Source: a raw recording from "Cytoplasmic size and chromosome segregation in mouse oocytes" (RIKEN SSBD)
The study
The authors artificially decrease or enlarge the cytoplasm of mouse oocytes, film them alongside controls, and test whether cytoplasmic size affects the acentrosomal spindle, chromosome alignment and the timing of anaphase in meiosis I.

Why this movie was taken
It is one of many recordings made to compare oocytes of different cytoplasmic size. Whether this one was halved, doubled or a control was not recorded, nor was the stage at the first frame. Left panel: confocal fluorescence, a maximum projection of 11 planes 4 µm apart, so depth is lost. Green (EGFP) is probably spindle microtubules and magenta (mCherry) probably chromosomes; both are inferred, not named in the archive. Right panel: transmitted light, middle plane only. The field is 53 µm wide (0.119 µm per original pixel), so the whole oocyte may not be in view. 200 frames, about 5.04 min apart, from 0 to 1003 min; 31 are missing and black. Jumps of the whole field are probably the microscope re-centring. Images are smoothed, gamma 0.8, with fixed contrast per channel; a weak channel can show mostly background, and bleaching is uncorrected. The movie was not chosen for its content and may be uneventful.

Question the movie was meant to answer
How do the two fluorescent signals and the oocyte change over the recording, and do the chromosomes align and separate, and if so when and how?

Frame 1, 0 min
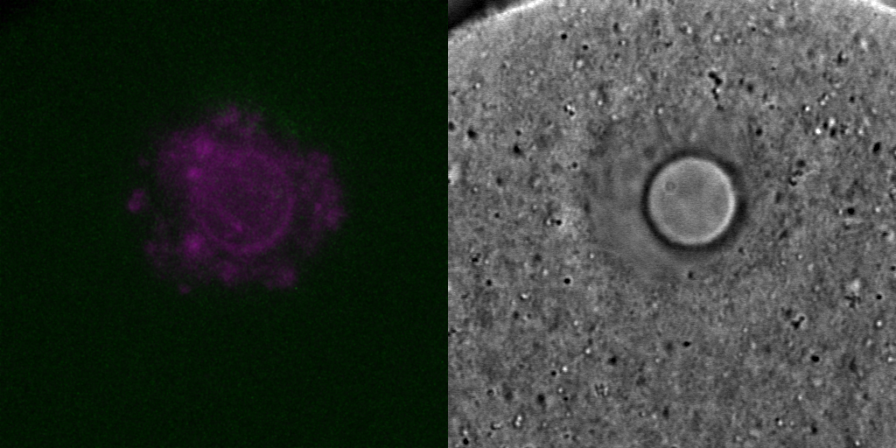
This mouse oocyte still appears to be in prophase I arrest, or only just leaving it. A granule-free nuclear area, the germinal vesicle, surrounds an intact, spherical nucleolus about 10 µm across. The probable chromosome signal forms a rim around the nucleolus and scattered clumps in a zone roughly 25 µm wide, so the bivalents are not yet gathered. The rim resembles the "surrounded nucleolus" chromatin known from fully grown, meiotically competent oocytes. The nuclear border is indistinct in the middle plane, so I cannot tell whether the envelope is fully intact.

The probable microtubule signal is only a dim cytoplasmic haze, slightly stronger beside the nucleus, with no spindle. In other work, Cdk1 activation dissolves the envelope and nucleolus. Without centrosomes, microtubules then grow from many acentriolar organizing centres and around chromosomes, and motors sort them into a bipolar spindle. Bivalents align, the spindle assembly checkpoint is satisfied, and APC/C triggers separase and anaphase I, usually with polar body extrusion at the cortex.

The experiment asks how cytoplasmic volume affects this sequence, perhaps by diluting nuclear factors or checkpoint signal. Part of the cortex curves past the nucleus, but most of the oocyte lies outside the field, so its size class cannot be judged.

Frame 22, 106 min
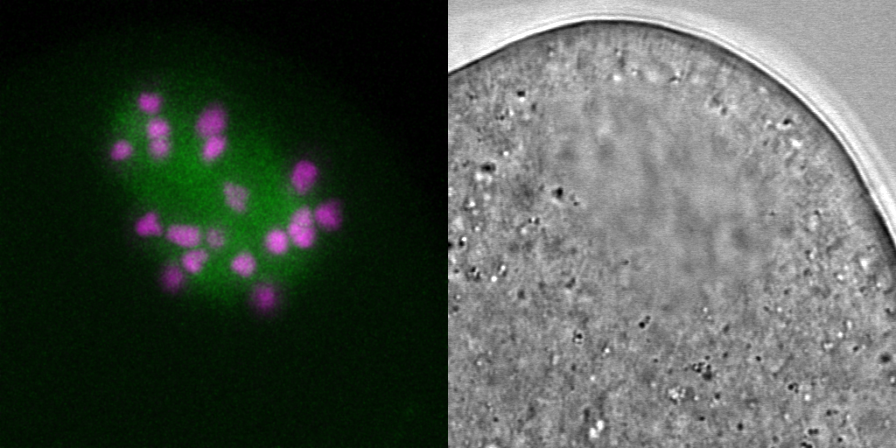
The oocyte has left prophase arrest and is in prometaphase I, with its chromosomes pushed outward by a growing microtubule mass. The germinal vesicle keeps a smooth border until 30 min, so the oocyte was still arrested at the first frame. By 40 min the border is lost and chromatin has brightened and collapsed around a shrinking nucleolus; at 45-50 min the nucleolus is gone and the condensing chromatin forms a cluster about 19 µm wide. Germinal vesicle breakdown therefore falls between 30 and 40 min, probably through Cdk1 activation.

The probable microtubule signal is barely above haze at 60 min, lies between the chromosomes at 71 min and is near its local peak by 81 min, consistent with nucleation near chromatin, though continued reporter expression could add brightness. The mass then mainly grows, from about 18 to 28 µm long. The chromosomes spread with it over about 28 µm as separate, compact bodies, most near its edge. In other mouse oocytes, microtubules likewise form an apolar ball before it elongates into a bipolar barrel (PMC12214816). The mass also clears granules from its interior. It is elongated, but I see no defined poles, and the chromosomes are not aligned.

The exposed cortex follows an arc of roughly 33-47 µm radius. That argues against a very small cell, but an arc this short cannot tell a control from an enlarged oocyte.

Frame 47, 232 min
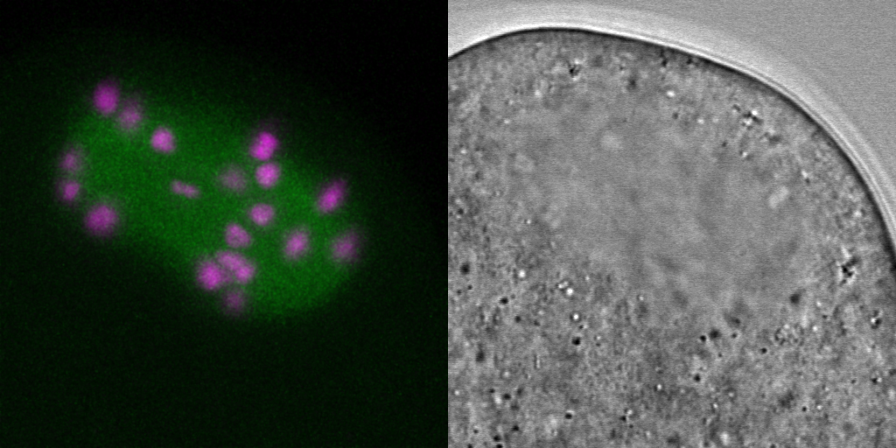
The oocyte is still in prometaphase I: its microtubule mass is lengthening along one axis, but it is not yet holding the chromosomes at an equator. The mass grows from roughly 33 to about 40 µm long, with the granule-free zone stretching alongside it. Most lengthening occurs by about 190-210 min, probably as motors such as kinesin-5 slide antiparallel microtubules apart. Its ends remain broad, so bipolarity is emerging without focused poles.

The bivalents keep changing position and never form a belt. About five occupy one end while most lie toward the other. This is not anaphase: the groups are unequal, and the bodies remain scattered between them. Unstable kinetochore attachments, known to be repeatedly corrected in other mouse oocytes, probably explain the movement. A thin, two-part body lying along the long axis at 192 and 232 min may be a bivalent under tension from both sides.

The mass seems long for a mouse meiotic spindle, which could suggest a large cytoplasm, but the oocyte's size remains unseen.

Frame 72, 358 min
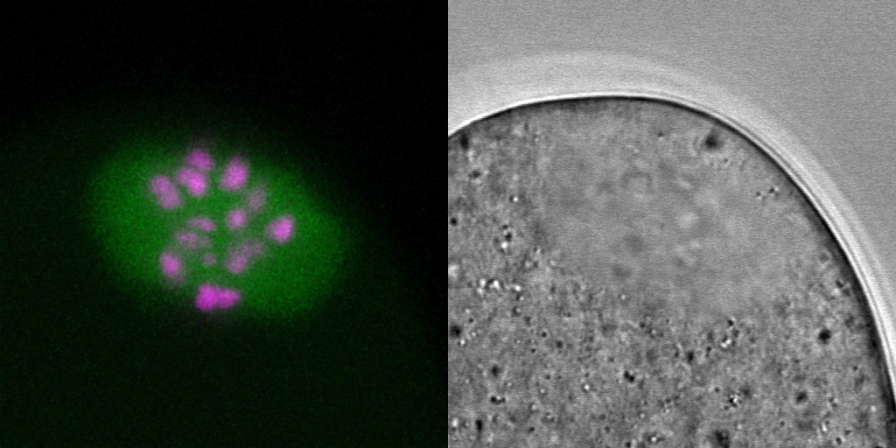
The oocyte has gathered its bivalents from both ends of the microtubule mass toward the middle, so it has reached late prometaphase I with a rough chromosome belt. At 272 min bodies still occupied both ends. The outlying group was partly drawn in by 292 min and had joined the middle third by 318 min. By 338 min most bodies formed a band across the spindle about 10-13 µm deep along its axis, probably moved by CENP-E-type motors and kinetochores gaining attachment to both sides. Several now look elongated or two-lobed, as expected of bivalents under tension.

Alignment is still imperfect. At 358 min the bodies form a looser ring with a clump at the spindle edge; a belt tilted in depth could look like this. The spindle is more compact, about 31 µm long against 40 before, though tilt would also shorten it in projection. This weakens my length-based hint of a large cytoplasm. Its ends remain broad, and no chromosome groups have separated, so there is no anaphase.

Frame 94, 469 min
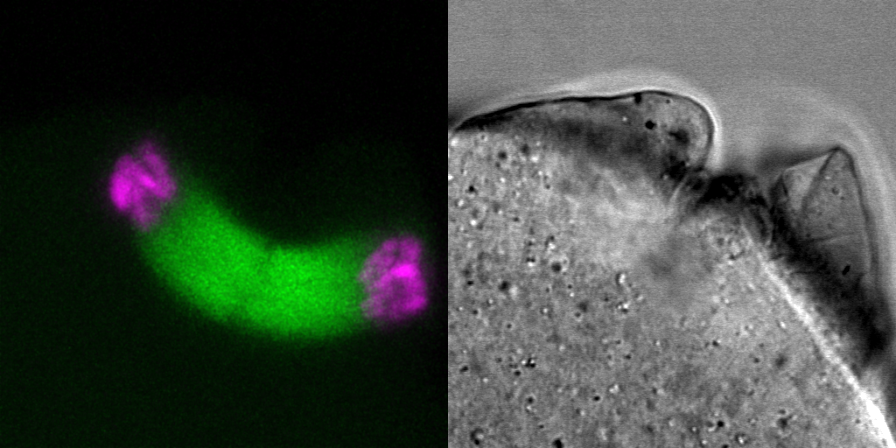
The oocyte completes chromosome alignment, enters anaphase I and begins asymmetric-looking cortical remodelling. Its bivalents stay in a loose ring until 393 min and form an edge-on belt by 413 min, with one body still held toward a pole. That body joins the belt by 418 min, leaving a plate about 9 µm deep that lasts until 444 min. Anaphase therefore starts between 444 and 449 min, probably through APC/C and separase, some 26-31 min after the last visible outlier aligned. A checkpoint waiting on that bivalent would fit, although other work finds meiosis I tolerates rare misaligned bivalents (PMC3898714).

One dim body leaves the plate early: it is about 7 µm poleward at 444 min, precedes one set at 449 and 454 min, then merges with it by 459 min. A poorly attached or prematurely separated chromosome could do this, but its identity is unresolved. Another body lies between the sets at 449 min. None remains at the midzone at 454 min, so no lasting laggard is seen.

The sets part quickly, 13 µm at 449 min, 23 at 454 and 32 at 469 min. The microtubule mass lengthens from about 27 to 33 µm by 449 min, then becomes a narrower, brighter arc capped by tight chromosome clusters, suggesting anaphase B sliding and bundling.

The overlying cortex flattens at 449 min and by 454 min raises a clear bulge near each set, with a furrow above the midzone that probably bends the spindle. In mouse anaphase II, Ran-GTP from each chromatid set similarly polarizes the cortex (PMC8448345). No polar body has separated.

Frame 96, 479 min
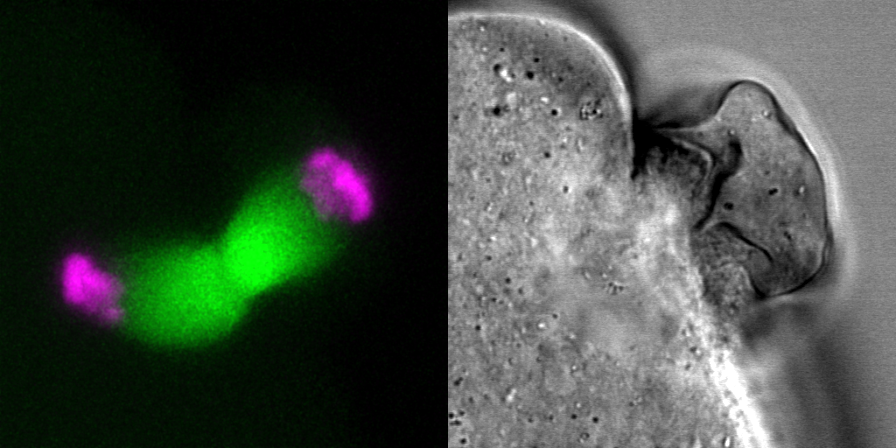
The oocyte resolves its two cortical bulges into one, committing a single chromosome set to a probable polar body. Between 469 and 479 min the spindle swings about 40°, while the cortex beside it turns slightly the opposite way, so this is not simply the oocyte rolling. One chromosome cluster now overlies the granule-poor lobe and the other lies deeper in the oocyte. The second bulge rounds out and fills with granular cytoplasm, apparently reabsorbed. In mouse anaphase II, uneven cortical actomyosin can rotate a parallel spindle this way; a similar imbalance is my guess here.

Meanwhile the furrow pinches the spindle on both sides, narrowing its midzone to roughly 7-8 µm. Probable microtubules brighten most beside the waist on the lobe's side, consistent with compaction and bundling, although tilt could add signal in projection. The clusters stay about 31-32 µm apart but flatten into plates, suggesting that elongation has stalled while cytokinesis proceeds. Microtubules still cross the neck, so the lobe has not separated.

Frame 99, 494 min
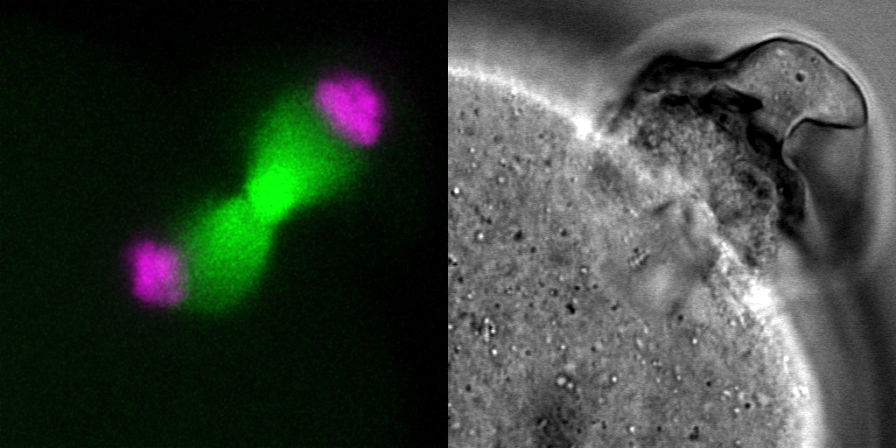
The oocyte drives cytokinesis further, with its anaphase I spindle set nearly perpendicular to the surface and only one probable polar body still projecting. The furrow narrows the spindle midzone from about 7 to 5 µm. Probable microtubules are brightest at and just beyond the waist on the polar-body side, as expected if an actomyosin ring gathers antiparallel bundles into a midbody precursor.

The spindle's bend relaxes from roughly 25-30° to 10°, and the former second bulge subsides into a smooth arc, supporting its reabsorption. The spindle axis turns another 18° or so, but the nearby cortex turns similarly, so this step probably reflects whole-cell rolling. The chromosome clusters remain about 30 µm apart and round up, so anaphase B has probably ended.

Granular cytoplasm now occupies the base of the projection, while the clear outer part shrinks and folds, perhaps as a retracting bleb. The clear lobe I described earlier is therefore probably only part of the polar body. Abscission has not occurred: microtubules still cross the neck.

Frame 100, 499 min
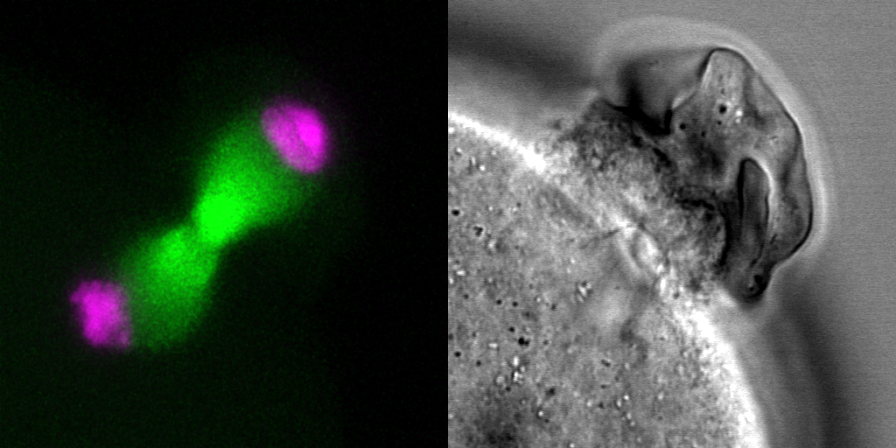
The oocyte is still in late anaphase I or telophase I, and its furrow keeps closing slowly while the polar-body surface remodels. The spindle waist narrows from about 5 to 4.3 µm in this interval, so the actomyosin ring is probably still compressing the midzone. The probable chromosome clusters stay about 30-31 µm apart on almost the same axis, strengthening the idea that anaphase B has ended. Microtubules stay dense on both sides of the waist, brightest toward the polar body, suggesting bundling in both half-spindles. A small lens-shaped structure lies at the neck where the waist crosses the surface, perhaps the constricting furrow around the future midbody.

The outer chromosome cluster becomes an oval with a dimmer centre, whereas the inner one stays compact; a tilted ring of chromosomes could look like this.

The clear lobe now spreads along the granular base with a deep fold. This weakens my suggestion of simple retraction: weakly supported membrane probably keeps blebbing and folding, although parts may also have moved into focus. Microtubules still cross the neck, so abscission is not visible.

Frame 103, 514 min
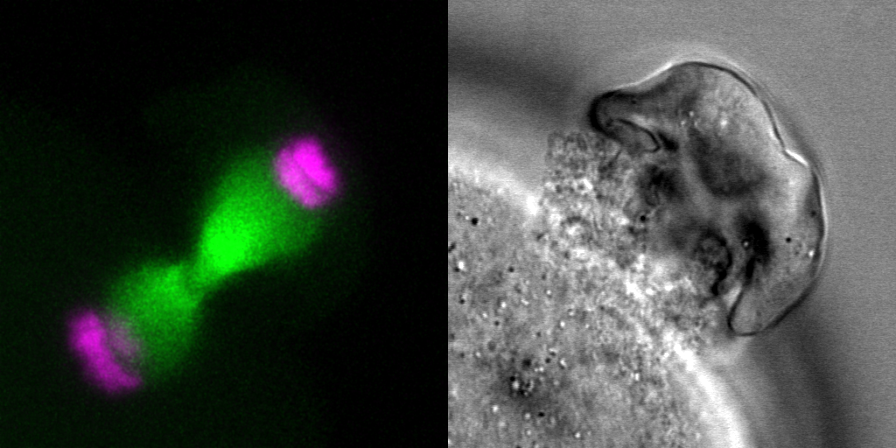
The oocyte is still dividing asymmetrically in late anaphase I or telophase I, with slow furrow ingression around its spindle midzone. The waist narrows from about 4.3 to 3.9 µm and a dimmer seam separates the two half-spindles. In other cells, dense midzone proteins can exclude label there, so the seam need not mean microtubules are cut.

The chromosome clusters stay about 31-32 µm apart and the waist keeps nearly the same place between them, about 14.5 µm from the oocyte's set, so neither half-spindle is being visibly shortened. Microtubules dim modestly beside the waist on the oocyte side while staying dense on the polar-body side, the first sign that the two halves are diverging.

The oocyte's chromosome cluster broadens from about 9 to 10.7 µm into a plate with a fainter spindle-facing layer, resembling its sister and supporting a tilted ring or plate. The polar-body surface keeps refolding, and small vesicle-like blebs appear beside its granular base. The neck membrane is obscured; abscission is not visible.

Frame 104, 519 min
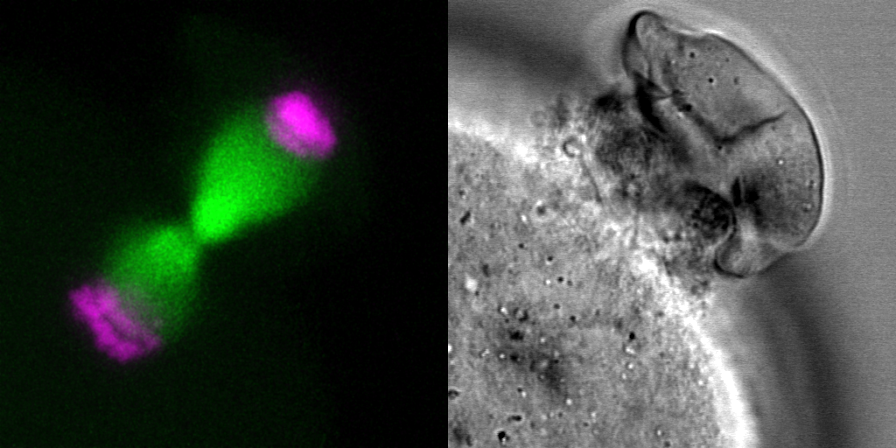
The oocyte tightens its division furrow further: the probable spindle microtubules narrow at the waist from about 3.9 to 3.3 µm, and the two half-spindles now meet as cones at a sharp, pinched junction. The actomyosin ring is probably compressing the remaining midzone bundles toward a midbody. The broad dim seam seen at 514 min has shrunk, so it was probably not a cut. Some signal still bridges the waist, and abscission is not visible.

The chromosome sets stay about 32 µm apart and the waist holds its place between them, consistent with finished anaphase B and a furrow closing in place. The oocyte's set widens to about 11.5 µm and shows two parallel layers across the spindle end, supporting a ring or plate seen nearly edge-on, while the polar-body set remains compact.

The polar body's clear lobe smooths its outer contour but keeps internal folds, so its membrane is still remodelling rather than simply retracting.

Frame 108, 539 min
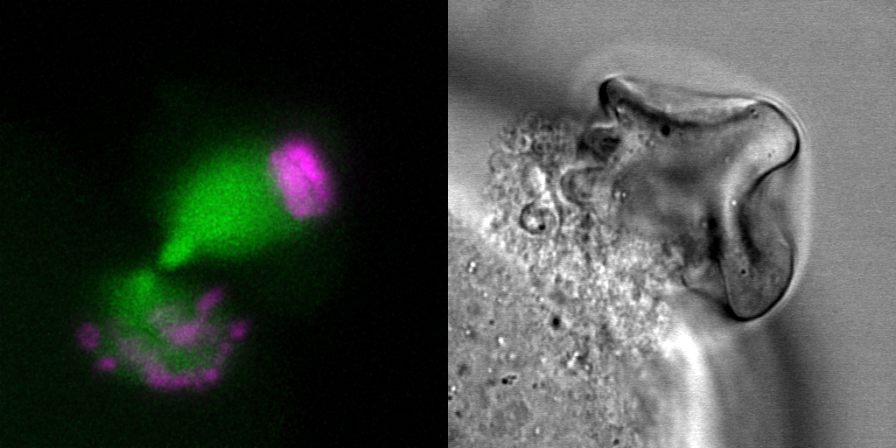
The oocyte appears to be leaving telophase I and starting prometaphase II, while its polar-body set stays packed. The oocyte's plate frays on its spindle-facing side at 524 min, opens into an arc or ring by 529 min, then breaks by 539 min into separate compact bodies, probably dyads, spread over about 20 µm instead of 12. They stay condensed, with no nucleus forming, as expected in mouse oocytes, which skip interphase; rising Cdk1 activity is my guess. This is dispersal, not a second anaphase.

The oocyte-side half-spindle dims and shrinks as its chromosomes spread around it, probably dismantling the anaphase array for rebuilding as spindle II. The polar-body half stays larger, tapering to a narrow bright bundle that faces a stub across a dim gap, resembling a midbody. Its core may exclude label, so abscission remains unproven. The sets' centres are now about 25 µm apart, down from 32, probably through dispersal and bending or tilt.

The polar body's clear membrane caves into deep folds, and vesicles become more prominent beside its granular base, possibly shed fragments.

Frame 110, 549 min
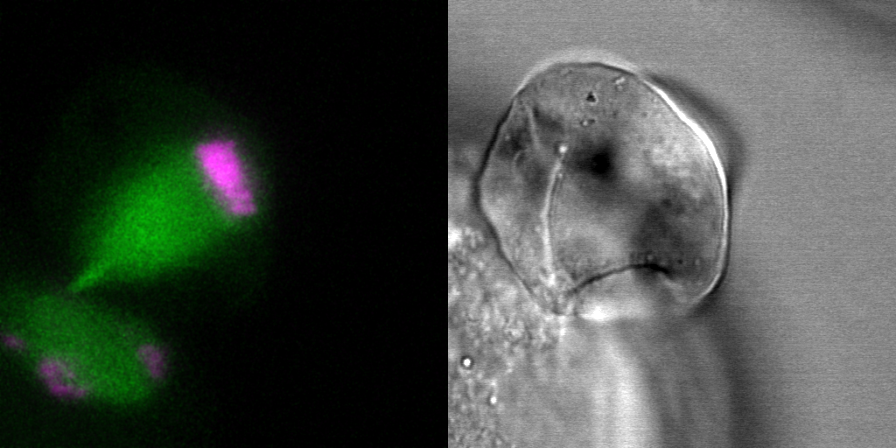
The oocyte is rebuilding a spindle in early prometaphase II, while the polar body rounds into a distinct, probably nearly separate cell. By 544 min the oocyte-side microtubule stub at the midzone has merged into a broader mass, which by 549 min is a smooth ellipsoid at least 20 µm long, steeply angled to the old spindle axis. Visible chromosomes sit at its edge, as in prometaphase I, which supports dispersal around new microtubules; some may now lie outside the field.

The polar-body half-spindle dims and stretches from about 19 to 23 µm, drawing its bundle into a fine tip at the body's boundary with the oocyte. This suggests further constriction or pulling of the midbody bridge, though abscission remains unproven.

The polar body's folds open out into a smooth contour about 30 µm across, perhaps through cytoplasmic inflow, swelling or renewed cortical tension; rotation could contribute. Because this mostly clear body encloses the half-spindle and its compact chromosome plate, I now think the clear lobe was the main polar body, not a peripheral bleb.

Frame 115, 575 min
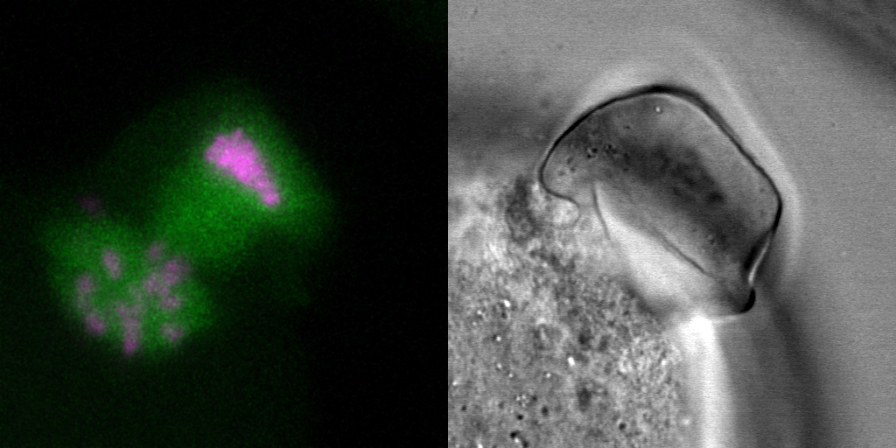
The oocyte remains in early prometaphase II, with its probable dyads spread over a rounding microtubule mass, while the polar body dismantles much of its leftover half-spindle. At 554 min the bodies line both long sides of the ellipsoid; by 575 min at least a dozen separate ones lie across its face, over about 14-18 µm. A shell around a ball would look like this, as might a spindle tilted toward end-on, so alignment cannot be judged. One faint body sits outside the mass at 570 and 575 min, possibly an uncaptured dyad.

The polar-body half-spindle broadens and dims while probable microtubule signal fills the surrounding cytoplasm, consistent with partial depolymerization releasing soluble reporter. Its fine tip, still clear at 554 min, is not visible at 570 min, but the oocyte's mass now overlaps the neck in projection and could simply hide the bridge, so neither its loss nor abscission is shown. The polar body's chromosomes stay clustered but loosen into a lobed wedge.

The sets' centres are now about 20 µm apart. The polar body flattens against the oocyte and folds again, so its rounding at 549 min was transient; weak cortical tension is my guess, with rotation contributing.

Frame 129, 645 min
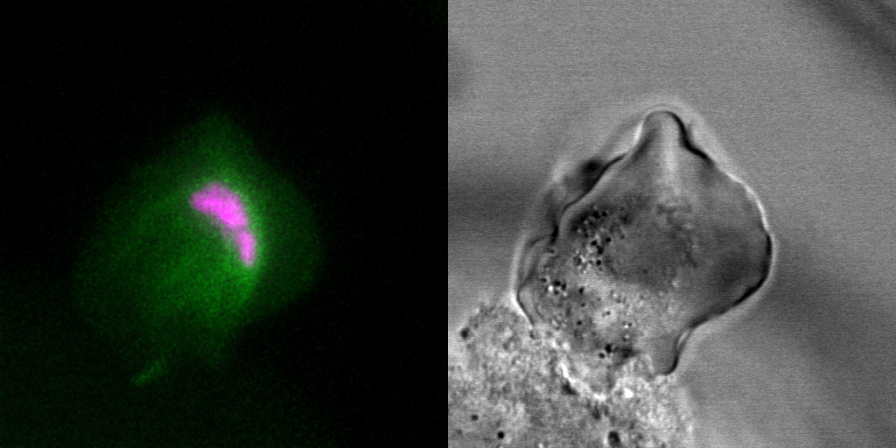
The polar body keeps its chromosomes condensed and reorganizes its remaining microtubules into a fan, while the oocyte's new spindle moves out of the imaged volume. At 585 min about 15 probable dyads are still spread over a round mass 15-16 µm across, without alignment. The mass then slides past the polar body, is a dim haze without distinct chromosomes at 605 min and is gone at 610 min. This looks like oocyte rolling or re-centring on the brighter polar-body set rather than spindle disassembly, so the outcome of prometaphase II is unseen.

As the mass moves aside, a thin microtubule tip appears from 585-590 min and is seen by 605-610 min as one of two arms running from beneath the polar-body chromosomes toward the oocyte. By 635-645 min the arms have merged into a fibrous fan beneath a thin, curved chromosome plate about 11 µm long. Depolymerization was therefore incomplete, or microtubules regrew. A granule-free oval matches this array; it does not enclose the chromosomes, arguing against nuclear reformation.

A short rod at the oocyte boundary is what remains of the bent outer tip of one arm. It could be the old midzone bundle re-exposed, with a midbody remnant at its end, or simply a stable arm tip; abscission remains unproven. The polar body grows peaked and shows more granules, through remodelling or rotation.

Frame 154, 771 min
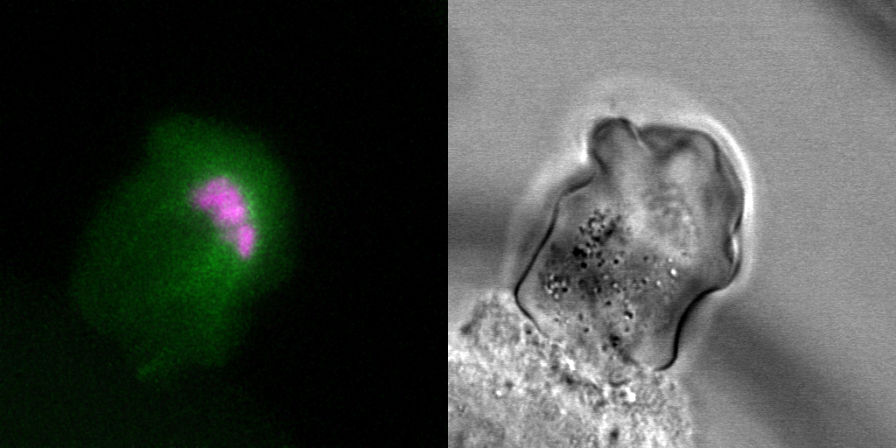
The polar body keeps a microtubule-rich zone around its condensed chromosomes, although the array slowly loses its open fan shape. The fibres beneath the chromosome plate become less distinct by 771 min, but probable microtubule signal beside the chromosomes stays a little over twice that of the surrounding polar-body cytoplasm throughout. This is reorganization into a shorter crescent with some loss of bundles, not clear disassembly. The granule-free oval that matched the fan shrinks to a wedge by about 706 min and is scarcely recognizable by 751 min; fewer fibres there would let organelles back in, although a focus shift or rotation could contribute.

The chromosomes round slightly from a thin curved plate into a wedge of about three lobes, still roughly 10-12 µm long. This suggests reduced spindle tension or tilt, with neither sister separation nor nuclear reformation.

The polar body's peak narrows into a rounded knob while the adjoining flank draws inward by roughly 3 µm, probably through slow cortical contraction. The rod at the oocyte boundary persists but dims and shortens slightly. A stable midbody remnant or a surviving arm tip would both fit; abscission is still unproven. The oocyte's own spindle remains out of view.

